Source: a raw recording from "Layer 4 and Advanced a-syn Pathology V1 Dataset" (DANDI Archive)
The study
Alpha-synuclein preformed fibrils, which seed Lewy-like aggregates, were injected into mouse primary visual cortex (V1), and neuronal calcium was imaged there in vivo: layer 4 at 3-6 months after injection, and other mice at a later stage of pathology.

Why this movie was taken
It is one of many runs collected to follow V1 activity. Live Scnn1a-Cre:GCaMP8s mouse 1095, 5 months after injection; the file does not say whether it received fibrils or was a control. Two-photon imaging of GCaMP8s, mainly in layer 4 excitatory neurons, which brightens when they fire; aggregates are not labelled. Left: fluorescence. Right: dF/F above each pixel's 30th percentile in this clip, 0% (black) to +136% (white); speckle is noise and embossed edges are motion. The run is labelled DG, read as drifting gratings; stimulus times are not stored. The clip covers 59.6 s of a longer run (raw frames 571-1170 of 1500, 10 Hz), four averaged per frame (0.4 s), so faster events are blurred. Frames were rigidly aligned, smoothed and downsized. Spatial scale is not recorded; orientation may be rotated or mirrored.

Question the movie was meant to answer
Which neurons in this field change their calcium signal during a visual stimulation run, when, and how do they relate to one another?

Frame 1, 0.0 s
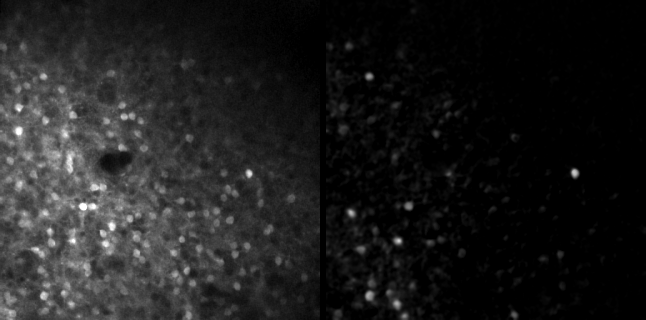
This is layer 4 of mouse primary visual cortex, where excitatory neurons receive thalamic input carrying retinal signals and pass it on, mainly to layer 2/3. When these cells spike, calcium enters through voltage-gated channels and GCaMP8s brightens, then dims as calcium is pumped out and buffered. Dozens of labelled somata sit in a diffuse glow, probably dendrites and axons; the large unlabelled oval is probably a blood vessel, which contains no sensor. Labelled cells thin out toward one dim corner, from weaker expression or poorer optical access, so silence there says little about firing.

Drifting gratings normally recruit subsets of V1 neurons according to orientation, direction and receptive-field position. The run can show which cells are active together; whether synuclein pathology alters this cannot be judged from one mouse of unknown treatment.

At this moment activity is sparse. About ten somata stand clearly above their own baselines, strongest in an isolated cell on the sparsely labelled side, with others scattered through the dense region below the vessel. Some of the brightest somata barely rise in dF/F, so their brightness probably reflects high sensor expression or steady calcium rather than a current burst. Without stimulus times, the active cells may be grating-driven or spontaneous.

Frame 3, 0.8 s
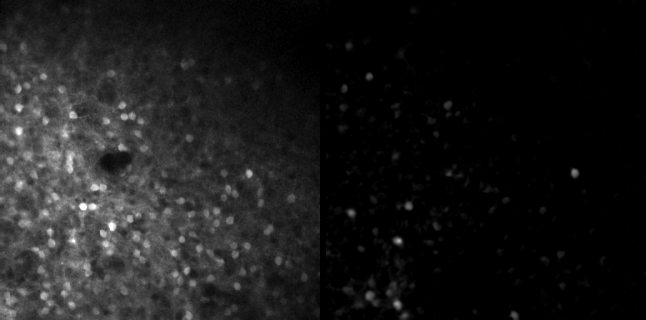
The group of cells that was active at the start is mostly winding down. The isolated neuron on the sparsely labelled side, the active cell near the upper edge of the dense region and one at its side all fall but stay above baseline, as expected when spiking slows and pumps and buffers clear calcium faster than it enters. The decline is not shared equally: a soma in the dense region below the vessel stays high with only a brief dip, so it is probably still firing.

Two other somata, one above the vessel and one near the edge of the dense region, jump to about +40% at 0.4 s but have already lost about a third of that by 0.8 s, so each probably fired a short burst. The active set is therefore partly turning over, rather than the whole layer shutting off together. The faint diffuse signal between somata also drops, probably reflecting less activity in dendrites and axons, though noise and slight motion contribute. A grating ending or changing could explain this; so could spontaneous fluctuation.

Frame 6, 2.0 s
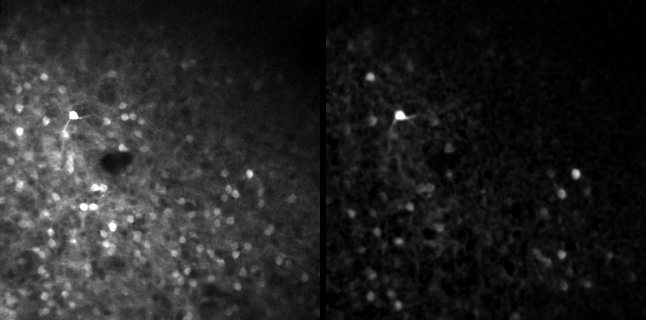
A neuron above the vessel has begun a strong bout of firing. Its soma is barely above baseline at 1.2 s, climbs steeply by 1.6 s and reaches the top of the dF/F scale at 2.0 s, so spikes are probably arriving faster than calcium is cleared. Two of its processes, probably dendrites, brighten with it. Spikes travelling back into dendrites and opening calcium channels there would do this, although synaptic input may add calcium and 0.4 s frames cannot show which compartment led. Nearby somata change far less, so a focus shift is an unlikely cause.

It is not alone. The isolated neuron rebounds by 1.2 s and stays high, so its earlier dip was a pause. A cell lower on the sparser side rises from about +10% to +85% by 1.6 s and is already easing at 2.0 s, when a neighbour of the isolated neuron joins, while the soma below the vessel that had stayed active fades. These onsets ride on a diffuse rise that peaks at 1.6 s, probably shared activity in dendrites and axons. A common input may therefore have arrived, a grating or a change in arousal, with each neuron responding at its own time.

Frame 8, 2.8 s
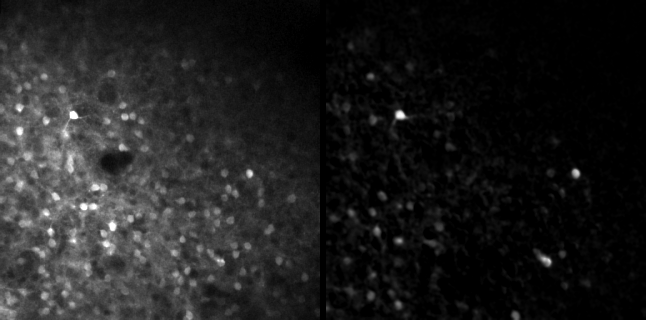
A new neuron is recruited in the lower part of the field, on the sparser side, while the bout above the vessel passes its dendritic peak. The recruited soma is faint at 2.0 s, clear by 2.4 s and strong at 2.8 s, so calcium is probably entering over several successive frames of spiking. Its signal extends to one side, either into a proximal dendrite or an adjoining cell. A soma beside it fades meanwhile, as does the neighbour that had joined the isolated neuron, which itself stays high. Proximity therefore does not predict shared timing here, fitting the intermixed orientation preferences known in mouse V1.

Above the vessel, the processes dim while the soma stays at the top of the dF/F scale, where a modest fall would be hidden. Firing has probably slowed, with thin dendrites clearing calcium faster because of their high surface-to-volume ratio. The diffuse signal also falls, consistent with less activity in the surrounding dendrites and axons.

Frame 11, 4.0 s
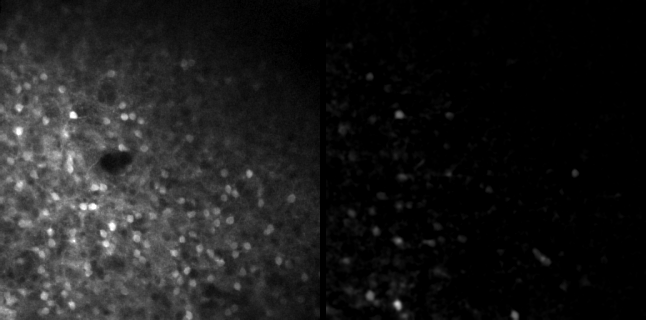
The three most conspicuous bouts are now ending, with calcium clearance outpacing entry. The neuron above the vessel leaves the top of the dF/F scale and falls to a moderate level by 3.6 s, its processes almost gone. This supports the earlier reading that its firing was already slowing. The isolated neuron falls stepwise to a weak signal. GCaMP8s usually dims within a few hundred milliseconds of a brief burst, so these tails of about a second probably include some continued spiking.

The recruited lower cell loses about 40% of its signal by 3.2 s and 70% by 4.0 s, whereas the weaker signal beside it loses only about a third. A thin dendrite would normally clear first, so an adjoining cell now seems somewhat more likely.

The shutdown is selective: a soma below the vessel holds a moderate level, and one near the lower edge of the dense region climbs by 4.0 s. The diffuse signal holds a low level until 3.6 s and then drops, probably as fewer dendrites and axons are active. A grating change or spontaneous turnover would fit.

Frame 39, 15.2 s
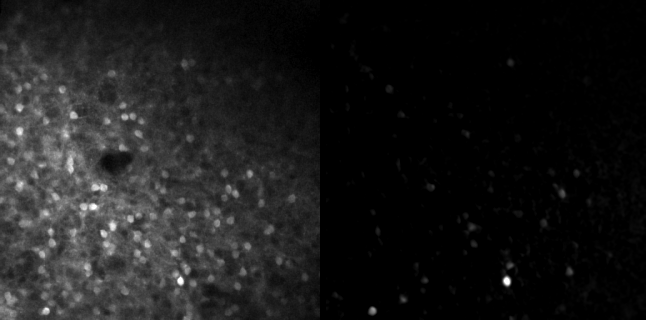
Active sets of neurons replace one another as diffuse waves cross the field. The neuron above the vessel refires, near the top of the dF/F scale at 4.4-4.8 s and again around 6.8 s, so its first bout was not its last. With the strongest wave, around 6.8 s, two somata below the vessel saturate, several near them follow and the isolated neuron joins more weakly. Most fade over the next few seconds. A soma near the isolated neuron then peaks at 10.4 s, during another wave.

A neuron near the lower edge of the field on the sparser side next enters a sustained bout, weak at 12.0 s and at the top of the scale by 13.6-15.2 s. Holding that level far outlasts the sensor's decay, so spiking is probably continuing. An adjoining soma joins at a moderate level. The isolated neuron and a triangular soma fire more briefly, peaking near 14 s.

This third wave begins at 13.6 s on the sparser side, is widespread by 14.0 s and collapses by 15.2 s. Shared dendritic and axonal activity, from a grating or arousal, could produce it, though motion may contribute. The lower-edge soma outlasts it, so neuropil contamination cannot explain its signal. Waves near 6.8, 10.4 and 14 s are spaced by roughly 4 s, which hints at a repeated drive.

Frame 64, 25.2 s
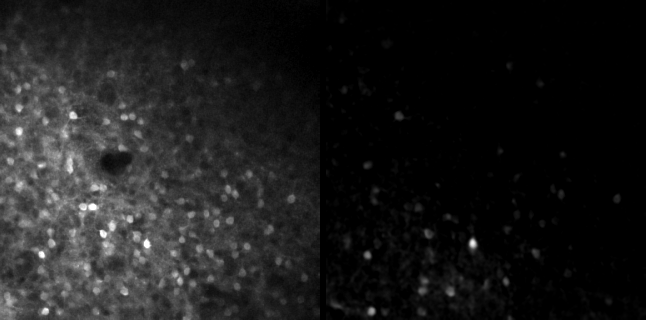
The lower-edge neuron has fired twice more, each time near a new diffuse rise. It decays to about half its peak by 17 s, rises again to near +108% at 18.8 s beside a weak diffuse rise at 17.6-18.8 s, and is dim by 21.2 s. With the next wave it brightens by 21.6 s and reaches the top of the dF/F scale by 22.4 s. The diffuse signal is widespread from 21.6 to 22.8 s while the vessel stays dark, which argues against stray light and favours shared activity in dendrites and axons, though motion or focus may contribute. Waves near 14, 18 and 22 s keep the 4 s spacing seen earlier, so a repeated grating is becoming more likely, though rhythmic arousal is possible.

The soma outlasts the glow again, then declines stepwise to a weak level by 25.2 s, probably as spiking slows. One soma left of the vessel peaks only briefly around 22.4 s, whereas another below it stays active from 21.6 s onward. A cell below and left of the vessel had also fired alone near 20.0-20.4 s, between waves.

Meanwhile a neuron below the vessel, weakly active with a small rise at 23.2 s, enters a strong bout at 24.8 s and holds it. Its later timing suggests different tuning or spontaneous firing, rather than one population-wide response.

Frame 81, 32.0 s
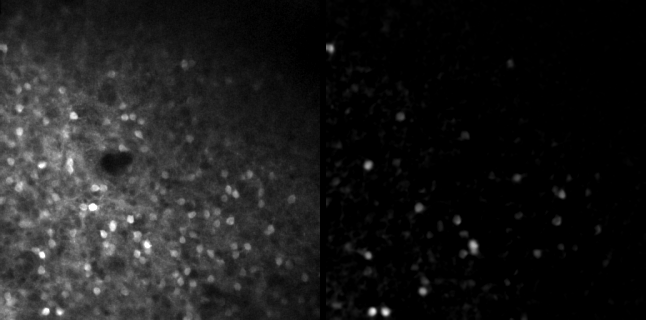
Two more waves of shared activity sweep the field, and the second recruits the most neurons so far. The first peaks at 26.4-26.8 s, with the isolated neuron, its neighbour and a soma low in the dense region all active. After a trough near 28 s, many somata rise together by 29.6 s, and the diffuse signal climbs to its peak at 30.8 s, then fades by 32.0 s. The vessel stays dark, so the glow probably comes from dendrites and axons. Waves near 14, 18, 22, 26.5 and 30.5 s are about 4 s apart, which favours repeated stimulation; in layer 2/3, neuropil follows drifting gratings more reliably than single somata do (PMC5519560). Rhythmic arousal remains possible.

Within the wave, neurons keep different timing. One left of the vessel stays near the top of the scale from 29.6 to 30.8 s, then weakens. The neuron above the vessel holds a moderate response with its processes lit until 30.8 s, when another above and to the sparse side of the vessel peaks. One of two somata side by side at the lower edge of the dense region saturates from 29.2 s, whereas its partner strengthens only at 31.2 s; both outlast the glow, so they are probably still spiking. The two-lobed signal below the vessel is probably two touching cells: one was strong at 25.2 s and holds steady now, while the other climbs to its own peak at 30.8 s.

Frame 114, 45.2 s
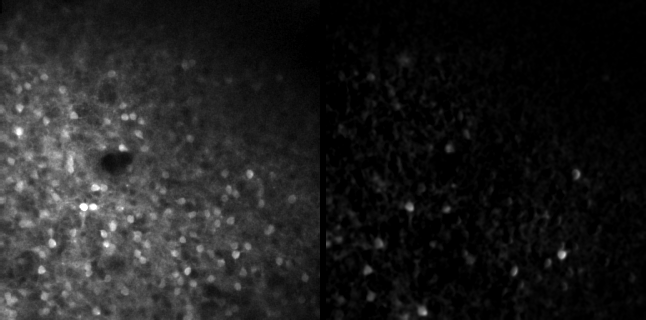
The neurons that dominated the past half minute fall silent together, and another set begins to take over. Waves peak near 34.5 and 38 s, keeping the 4 s spacing. In the first, the lower-edge neuron on the sparser side fires again to about +120%, beside the neuron left of the vessel and one of the side-by-side lower-edge pair, while the second cell of a bright pair below the vessel reaches almost +100%. In the next, the neuron above the vessel peaks near +98% and one low in the dense region near +126%. From about 39 s all of these decline, and by 42-43 s they are near baseline.

Tissue movement, with displaced soma edges, begins near 38 s and continues into a broad glow at 40.8-42.8 s. Arousal or locomotion could cause both the movement and the turnover. A small lasting change of focal plane could exaggerate the handover, but the same somata remain visible before and after, so real silence is the better reading for most.

A neuron at the vessel's edge rises from 40.4 s, peaks at 43.2 s, then declines over about 2 s. Neurons left of and below the vessel flare within one frame at 41.6 s, peak by 42.4 s and fade sooner. Later, the first cell of the bright pair holds a moderate response, and two cells on the sparser side strengthen by 45.2 s.

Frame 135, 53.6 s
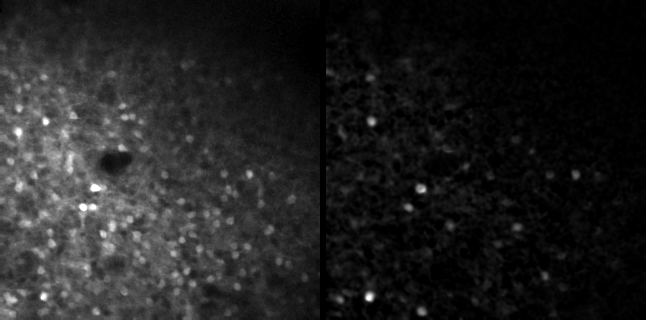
A new set of neurons fires in two waves, peaking at 46.8 and 50.4 s and so keeping the 4 s spacing, with different durations. The first wave lifts one cell of the bright pair to about +120%, drives a low cell in the dense region to the top of the dF/F scale and raises a sparse-side cell to a brief peak at 46.8-47.2 s. The low cell then stays near the top to 53.6 s, so it is probably still spiking.

In the second wave the isolated neuron jumps from weak to saturated within one frame at 49.2 s, another sparse-side cell follows and the active pair cell saturates at 49.6-50.4 s. All three fall after about 51 s. The pair's other cell, strongly active near 30 and 34 s, stays silent despite its bright baseline, so these touching cells have exchanged roles. A thin process below the active one, probably a dendrite, is lit at 49.6-50.0 s and gone by 50.8 s while its soma is still near the top, consistent with fast dendritic clearance or slowing spikes.

A soma below the pair and toward the sparse side peaks only at 51.6 s, on a second hump of the diffuse signal; motion may contribute there. Just under the vessel, a neuron quiet through 53.2 s brightens within one frame at 53.6 s, probably starting a burst. This staggered order fits different tuning or spontaneous turnover.

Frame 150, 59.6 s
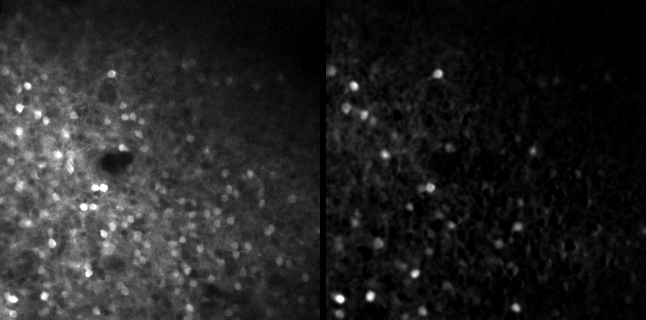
Firing passes from one set of layer 4 neurons to another over two more waves. The neuron under the vessel did start a burst at 53.6 s: it reaches the top of the dF/F scale at 54.0 s and stays near it to 55.6 s. During that wave, which peaks at 55.6 s, the active cell of the bright pair, an upper dense-region cell and one at the lower edge of the dense region also reach about +125 to +132%. The isolated neuron fires twice, near 54.8 and 57.6 s.

By 56.8 s the diffuse signal is almost gone. It is the trough of the same 4 s rhythm rather than necessarily a change of focus, and the low dense-region cell stays active through it. The under-vessel and pair cells then rebound only partly. A lower soma joins at 58.0 s and a neuron well above the vessel by 58.8 s. By 59.2 s the soma touching the under-vessel neuron is the brighter of the two, so even adjacent cells differ in timing, probably from different inputs or tuning. Several upper dense-region cells strengthen by 59.6 s.

The glow at 58.4-58.8 s is the strongest of the clip, but tissue movement is also largest at 58.8 s, so its size partly reflects displaced cells. Arousal or locomotion could explain the movement, while the timing still fits the recurring drive.

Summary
Layer 4 excitatory neurons receive thalamic visual input and pass it mainly to layer 2/3. Spiking admits calcium and brightens GCaMP8s; clearance dims it. Small sets of neurons fired here, never the whole visible population, and the sets changed slowly while a diffuse signal, probably from dendrites and axons, rose and fell about every 4 s.

The neuron above the vessel began a bout at 1.2-2.0 s, its processes brightening and then dimming before its soma. It fired again near 5, 7 and 10 s, went mostly quiet until about 21.5 s, and gave weaker bouts until about 39 s. The isolated neuron was active at 0-3 s and again near 7, 14, 18.5, 27, 47, 49-51, 55 and 57.6 s. The lower-edge neuron on the sparser side fired strongly near 13.6-15.6, 18.8, 22.4 and 34.5 s; the side-by-side pair at the lower edge of the dense region was strongest at 29-36 s. Around 39-43 s these dominant cells fell silent, and others took over, including one of the bright pair, a low dense-region cell and the under-vessel pair. Tissue movement became clearer from about 38 s and peaked at 58.8 s.

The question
The movie answers this partly. Which neurons change, and when, is clear for the strongest cells: the neuron above the vessel and the lower sparse-side cell (2.8 s), the two saturated cells below the vessel (6.8 s), the lower-edge neuron (15.2 s), the cells of the 30 s wave, and the bright-pair, low and under-vessel cells after 45 s. Weak cells are uncertain in noise and motion.

Relationships are of two kinds. Many neurons share the 4 s rhythm of the surrounding signal, but membership changes slowly: the pattern of active somata resembles that of the next 4 s cycle (correlation about 0.6), only weakly the one after, and not at all by 12 s. Of about 30 cells clearly active at 20-39 s, only 4 were also clearly active after 45 s. Adjacent cells often differ. Without stimulus times, grating tuning cannot be assigned, nor can synuclein effects be judged.

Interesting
1. The field-wide signal repeats every 4.0 s for the whole minute. The same period, at almost the same delay from the start of recording, appears more weakly in another grating run from this mouse. It is strong, at a different delay, in a grating run from a second mouse, and absent from the one spontaneous run examined, recorded two months earlier. A stimulus cycle locked to the recording is therefore more likely than rhythmic arousal. Confidence is high for the period and moderate for the cause. Test with stimulus, running and pupil records, after neuropil subtraction.

2. Active sets last for several cycles and then change, most sharply around 39-43 s. A stimulus that repeats each grating before changing it would do this; so could adaptation or slow changes in excitability. A second mouse's grating run shows a similar rate of turnover, so it is not peculiar to this field. Tissue movement accompanies the sharpest change, and a small focal shift may exaggerate it. Some silenced cells also end up to about 15% below their reference level, partly because their own earlier firing raised that reference. Confidence is high for the turnover and low for its cause. Test with stimulus identity, repeats and axial-drift correction.

3. Touching neurons fire at different times. In the bright pair, one cell was strong near 30 and 34 s and the other from 45 to 58 s; the under-vessel pair and the two-lobed signal below the vessel also split. Their inputs or tuning probably differ. Confidence is high for the timing and low for the cause. Test by mapping each cell's orientation and receptive field.

